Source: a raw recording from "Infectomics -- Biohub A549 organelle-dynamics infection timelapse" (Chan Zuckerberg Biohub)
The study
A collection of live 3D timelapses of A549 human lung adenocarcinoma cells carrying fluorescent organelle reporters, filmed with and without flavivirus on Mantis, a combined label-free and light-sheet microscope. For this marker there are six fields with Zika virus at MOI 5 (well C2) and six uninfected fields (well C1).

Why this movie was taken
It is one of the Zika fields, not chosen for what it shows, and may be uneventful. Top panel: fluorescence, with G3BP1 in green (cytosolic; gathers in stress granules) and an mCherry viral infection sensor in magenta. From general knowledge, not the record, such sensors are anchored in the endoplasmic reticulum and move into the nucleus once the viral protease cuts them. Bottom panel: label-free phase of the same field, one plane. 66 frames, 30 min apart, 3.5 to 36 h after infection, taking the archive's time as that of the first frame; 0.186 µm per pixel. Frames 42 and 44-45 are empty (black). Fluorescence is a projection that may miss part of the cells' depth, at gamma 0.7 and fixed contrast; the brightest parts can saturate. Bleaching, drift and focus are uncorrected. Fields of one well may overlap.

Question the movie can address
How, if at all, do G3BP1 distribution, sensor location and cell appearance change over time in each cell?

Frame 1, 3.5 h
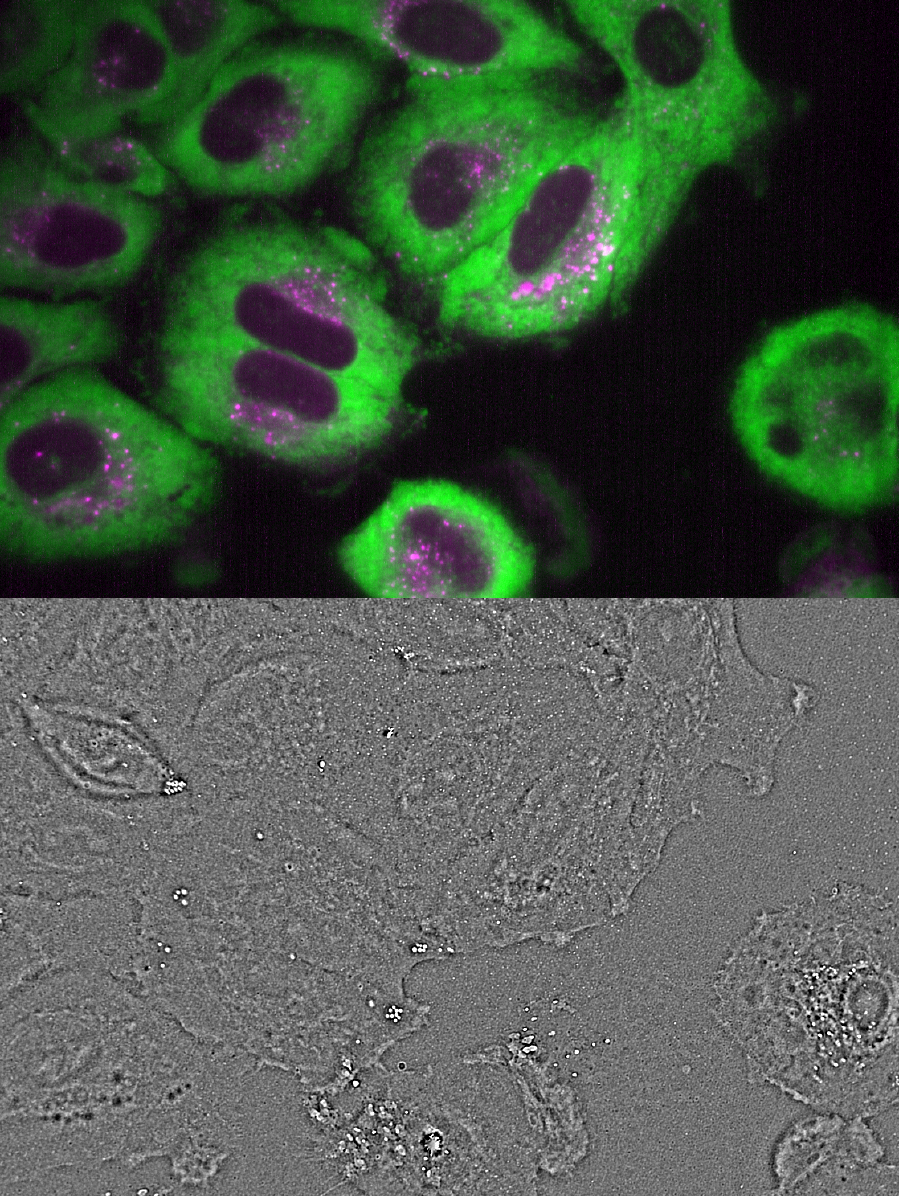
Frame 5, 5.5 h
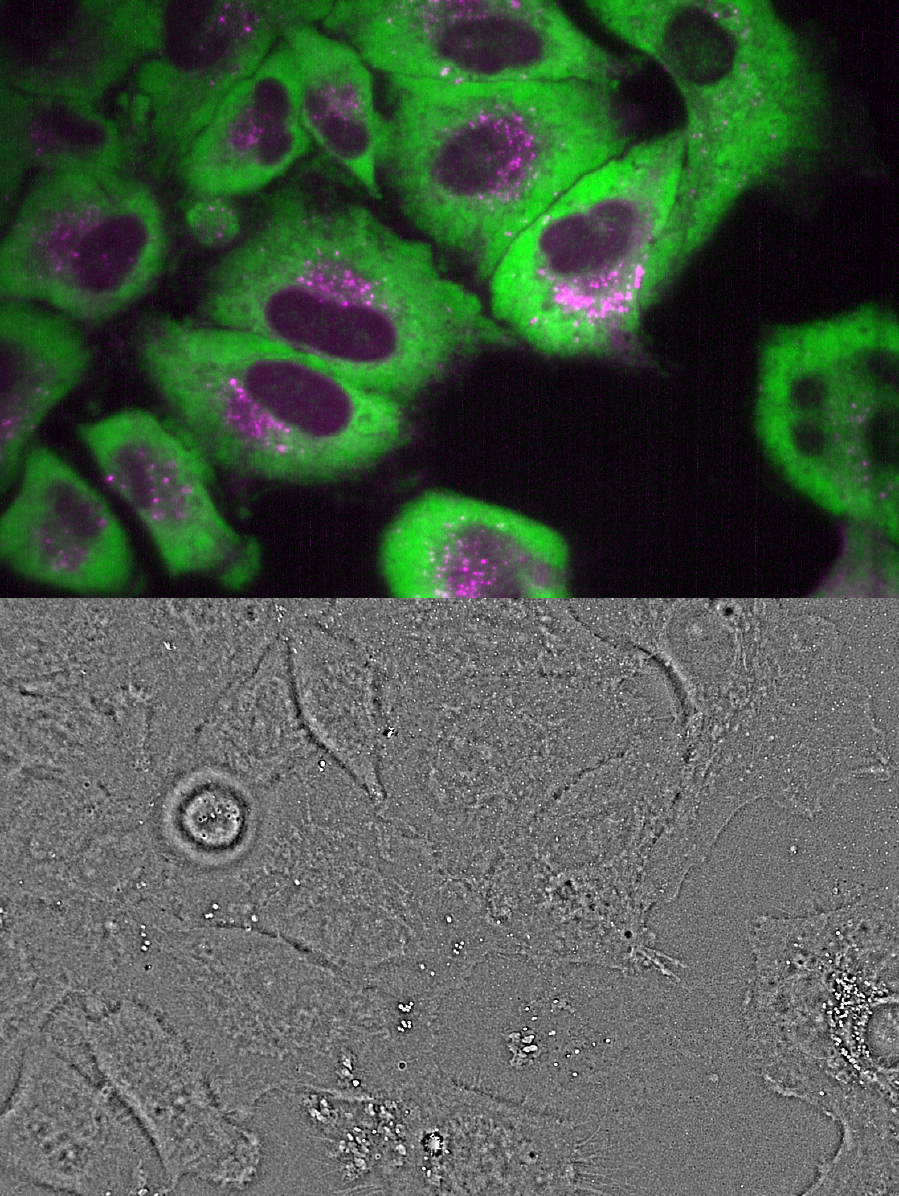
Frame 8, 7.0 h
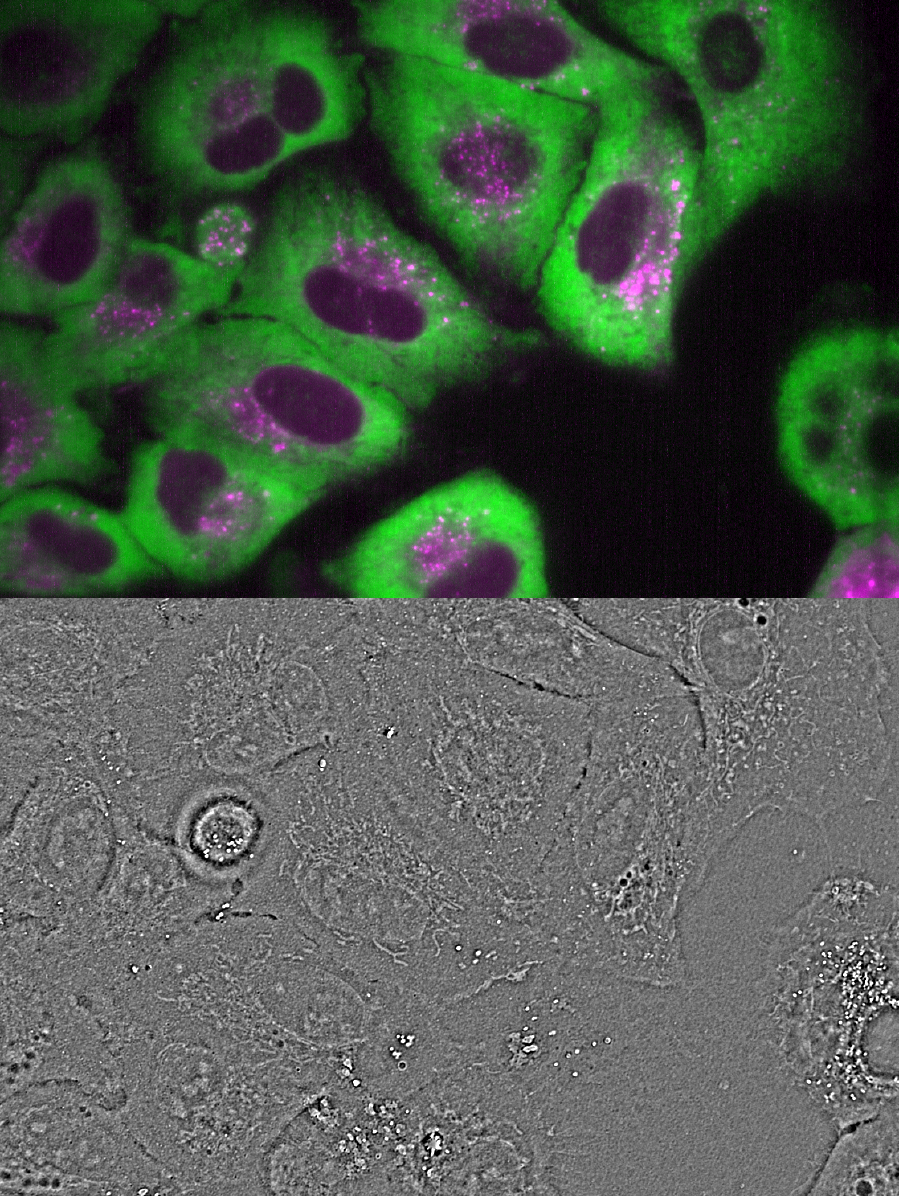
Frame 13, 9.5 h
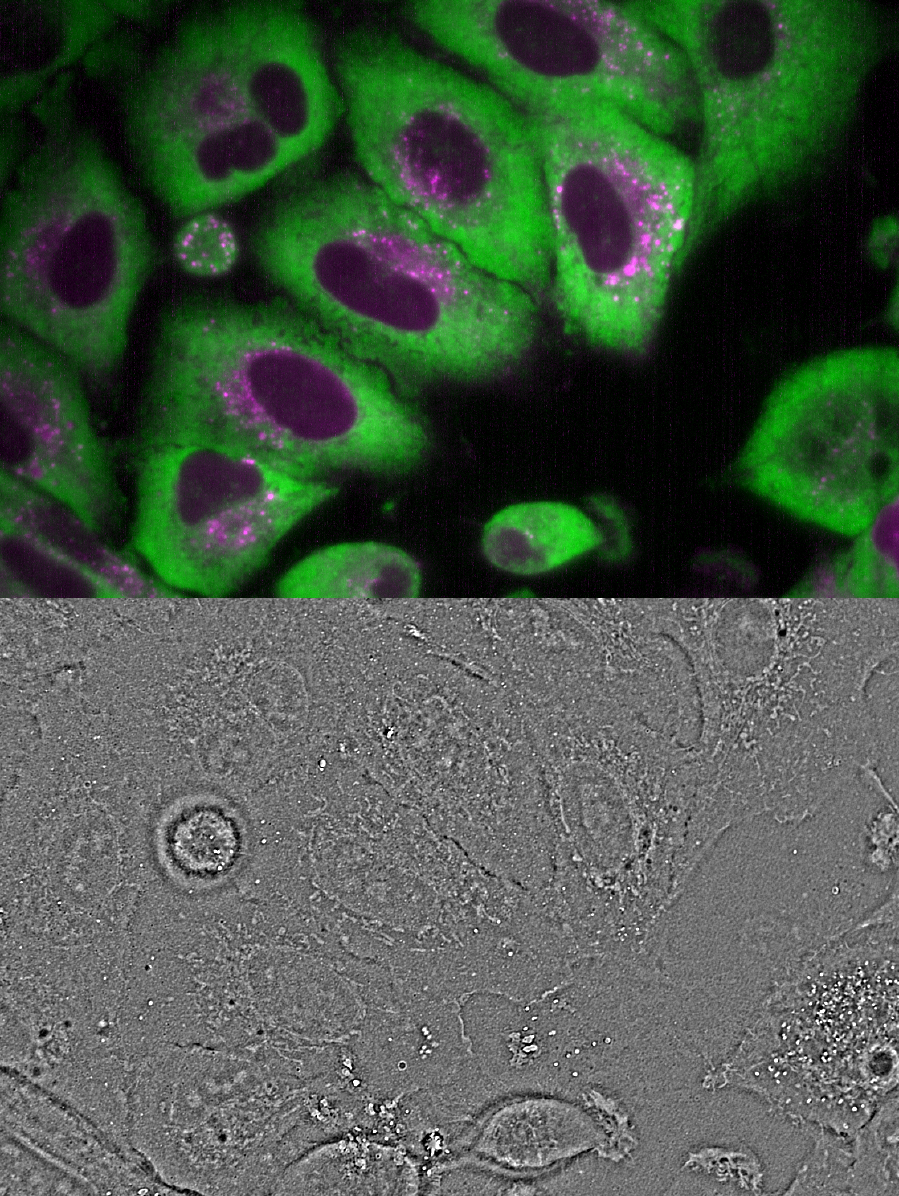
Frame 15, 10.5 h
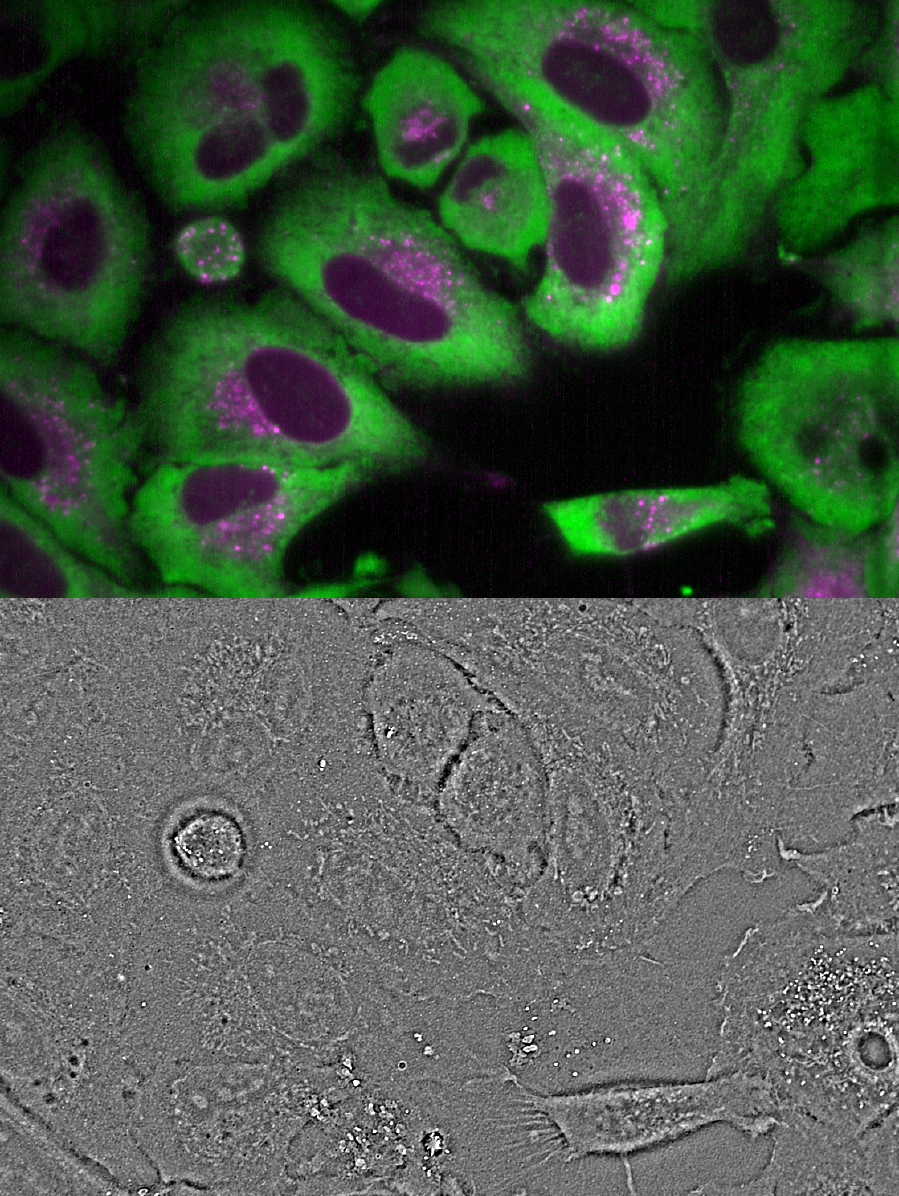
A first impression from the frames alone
Two probable sister cells differ by about 17 h in sensor onset, and the late branch responds beside the early cell. Seen in frames: the paired cells can be followed from 3.5 h. The upper cell's nuclear mCherry climbs from about 11 h, it forms granules by 15.5 h and it never divides. The lower cell stays mCherry-poor and divides at 17.5-18 h. Only then do its daughters respond: one gains nuclear mCherry from about 28.5 h with granules at 33 h, the other has granules at 35 h. Established: a flavivirus usually needs many hours to make and release progeny. Inference: this could be local second-round infection from the early cell, or a delayed start in one sister. The notes treat these cells separately and do not join the lineage. That they are sisters is inferred from their packing at 3.5 h, not from a division seen here.

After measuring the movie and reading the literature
Neighbouring cell shows infection signal 17 hours later
In one Zika-treated film, one of two cells pressed together at the start switched on the infection sensor at about 12 h, while the other divided and only one of its two daughters did so, some 17.5 h later; this is a single case and the source of the late signal is untested.

The test that would tell local spread from a delayed start could not be run: there is one late event, and entry was not blocked. What follows is a timing result in one pair of cells.

Two cells with parallel nuclei lie pressed together at 3.5 h. Followed through the film, they differ. The upper cell's nuclear sensor rises from 12.0 h, G3BP1 granules appear at 15.5 h, and no division is seen. The lower cell shows no sustained rise and divides at 17.5 h. One of its two daughters, the right one, stays dark at 26-29 h, rises from 29.5 h (30.0 h by a stricter baseline) and has granules at 33.0 h. The gap is 17.5-18 h.

The left daughter also shows granules, from 35.0 h, but its nucleus stays dark. Its count (12-14) barely exceeds detector background (up to 13), so this rests on the clear view in a check. Whether it is infected is unknown. Sister status of the first two cells is inferred from packing; an uninfected field holds a similar pair that stays dark.

Some readings go the other way. The lower cell reaches 16-18 just before mitosis and the right daughter 14-24 just after, where puncta crowd the nucleus. A third cell has the strongest nuclear sensor yet no clear granules, so sensor and granules are not tightly linked.

That third cell matters for the source. Positive from 11.5 h and omitted by the first reader, it is nearer the late daughter at onset (21 um) than the upper cell is (32 um). At least one other cell pressed against the upper cell stays dark. Of 26 late-starting tracks inspected in five fields of one well, only this daughter was a clear late switch. The fields may overlap and the detector misses some nuclei.

Ordinary variation in first infection is the best guess (about 50%); a new infection from any source is about 35%, and from the upper cell about 12%.

The two-dimensional projection may miss depth, so puncta above a nucleus can raise a reading and granules moving into view could look sudden. It is unlikely to make the right daughter's sustained, uniform nuclear rise while its neighbour stays dark. Measurements used every non-blank frame, with no time averaging of the traces; bleaching and focus are uncorrected.

The record reports no results. The nearest paper opened, PMC5850402, shows Zika reporter onset from 8-9.5 h in A549, then a rise to 28 h and a plateau. What is left as new is one late lineage case.

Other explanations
1. New infection after the first round, about 35%: from A about 12%, from P, other cells or the medium about 23%. For: A and P are positive 17-18 h before D2. Against A in particular: P is nearer (21 against 32 um), and at least one other cell pressed against A from about 26 h stays dark to 36 h by eye. Against spread in general: 1 late switch in 5 fields, with limited power.
2. Division delayed the sensor in an already infected B, about 8%. For: B and early D2 have a few raised readings; D2's rise follows division by 12 h. Against: those readings sit under crowded puncta; D1 never switches; in another field a sensor-positive cell appears by eye to divide into positive daughters.
3. Artefact, other or unknown for D2, about 7%. Against artefact: stepwise tracking, uniform nuclear fill, and no rise in adjacent D1.
4. D1 granules: early infection before detectable sensor release, or another stress. Not resolved; the film ends 1 h after they appear.

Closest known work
PMC5850402 (opened, passages), the nearest: A549 cells with a Zika protease-released nuclear reporter, MOI 10, live. Same: nuclear shift in single cells from 8-9.5 h, none in mock, infected fraction rising to 28 h then flat. Differs: a different reporter and no G3BP1; no lineage or neighbour comparison in the passages read. Left as new: one late lineage case with granule timing, n = 1.
PMC9640912 (opened, passages): dengue reporter in U2OS, linear nuclear rise and per-cell half-time. Differs in virus and cell; no lineage in passages read.
PMC6613768 (opened, passages): Zika at MOI 5 in Huh7, about 10% of infected cells with stress granules at 24 h. Same: granules in a minority of cells; differs: immunofluorescence at a set time, no per-cell timing.
PMC5671993 (not opened, abstract): herpes simplex onset varies by over 3 h between cells.
PMC5094736 (not opened, abstract): HIV cell-to-cell spread and onset timing.
No paper on differing Zika onset in sister cells was found in the searches made.

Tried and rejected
Segmentation by green exclusion missed many nuclei; curated points with local refinement replaced it. A first spot count picked up bleed-through and noise; a relative-contrast count replaced it but still has background. The bright-nucleus tracker gave 16 tracks even in the uninfected field, so its counts were not used and the 26 late Zika tracks were checked by eye. Not run: shuffled-onset clustering (1 event), lineage pairs in other fields, nuclear traces of all cells, the remaining uninfected fields.

